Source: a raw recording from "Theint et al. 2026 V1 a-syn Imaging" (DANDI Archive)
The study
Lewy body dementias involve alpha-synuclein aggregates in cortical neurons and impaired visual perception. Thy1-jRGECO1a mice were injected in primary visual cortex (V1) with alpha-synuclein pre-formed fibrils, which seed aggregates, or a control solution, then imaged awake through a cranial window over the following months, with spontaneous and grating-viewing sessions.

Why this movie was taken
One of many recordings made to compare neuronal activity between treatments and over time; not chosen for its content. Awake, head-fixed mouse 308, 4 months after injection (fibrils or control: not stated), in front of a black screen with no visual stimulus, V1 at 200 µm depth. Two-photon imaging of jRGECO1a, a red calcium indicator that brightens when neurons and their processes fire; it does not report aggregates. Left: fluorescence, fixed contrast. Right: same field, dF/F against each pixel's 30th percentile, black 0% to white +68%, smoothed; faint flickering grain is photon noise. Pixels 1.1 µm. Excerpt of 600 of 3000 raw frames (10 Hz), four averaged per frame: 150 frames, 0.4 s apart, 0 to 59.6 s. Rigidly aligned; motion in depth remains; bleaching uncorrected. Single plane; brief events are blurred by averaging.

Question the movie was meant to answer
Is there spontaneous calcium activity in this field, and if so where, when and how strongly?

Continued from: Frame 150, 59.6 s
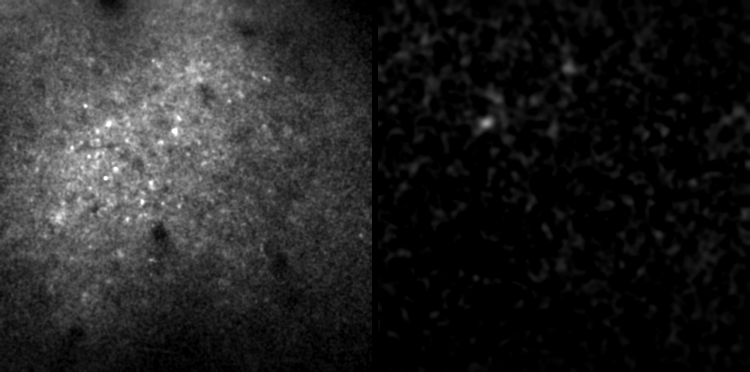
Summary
Layer 2/3 neurons here probably fire sparsely, as local excitation recruits a few cells at a time and shared input occasionally drives many together. Spikes admit calcium, which brightens jRGECO1a; in other work on Thy1-jRGECO1a mice its signal halves in about 0.11 to 0.18 s [PMC6181368], so bursts lasting one or two frames are expected.

For most of the minute, single small somata or processes rose for about 0.4 to 3 s against quiet neuropil. Better candidates for firing peaked at 4.4, 19.6, 26.4, 33.2, 47.2, 55.2, 56.4 and 58.8 s. One strong synchronous event began at 16.0 s, raised neuropil by 22 to 30% everywhere, halved by about 17.2 s and ended by 19.2 s. Weaker shared rises, mostly of about 4 to 10%, came at 1.6, 10.4, 28.4, 33.6, 42.4, 44.0 and 47.6 to 48.0 s.

The brain clearly moved only at 16.0 to 17.6 s, when steady puncta smeared and lost up to a fifth of their height. At 11.6, 39.2 and 47 to 48 s they were nearly unchanged, so local changes there are more likely activity than structures passing through focus.

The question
The movie answers it fairly well. Spontaneous calcium activity is present: sparse and brief, scattered over the upper, central and left tissue, with a few sites in the right and lower tissue. The best local evidence is sites that rose and fell among unchanged puncta: the lower-left body and the soma beside the dark gap at 32.8 to 33.6 s, the upper-left site ramping from 45.6 to 47.2 s, and the left-edge soma at 47.2 to 48.4 and 54.8 to 55.6 s. The 16.0 s event is the best evidence for network activity, since cells at the left edge and right were already up at 15.2 s, before the movement.

Strong sites stand far above their surroundings, while neuropil changes are modest except at 16 s. Exact amplitudes and event rates remain uncertain because the brightest cell exceeds the display's range, averaging blurs fast events, small depth shifts cannot be excluded, and bleaching probably lifts early dF/F. Treatment effects cannot be judged.

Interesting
1. The upper-left site lies on a steady punctum yet peaks at 0.0, 2.0, 33.2 and 47.2 s and rises again at 59.6 s, while neighbouring puncta do not change. Trapped indicator should not vary, so a repeatedly active small soma, dendrite or bouton is likelier than movement. I am confident that it recurs and moderately confident that it fires. Fast volumetric imaging with a calcium-insensitive second fluorophore would test it.

2. The left-edge soma and a few other sites tend to rise with the small neuropil rises, even outside the 16 s event, and several reappear at 47.6 to 48.0 s. They may be a co-active group driven by shared input, perhaps with arousal. I am fairly confident of the association, but have low confidence in a behavioural cause. Pupil, treadmill and axial-motion recordings would test it.

3. Several puncta stay bright throughout while others come and go. They could be lysosomal indicator, which is known for jRGECO1a [PMC4846379], or swollen neurites, and their steadiness argues against firing. I am fairly sure that they persist, but unsure what they are. Staining the same tissue for LAMP1, neurite markers and phosphorylated alpha-synuclein could identify them.

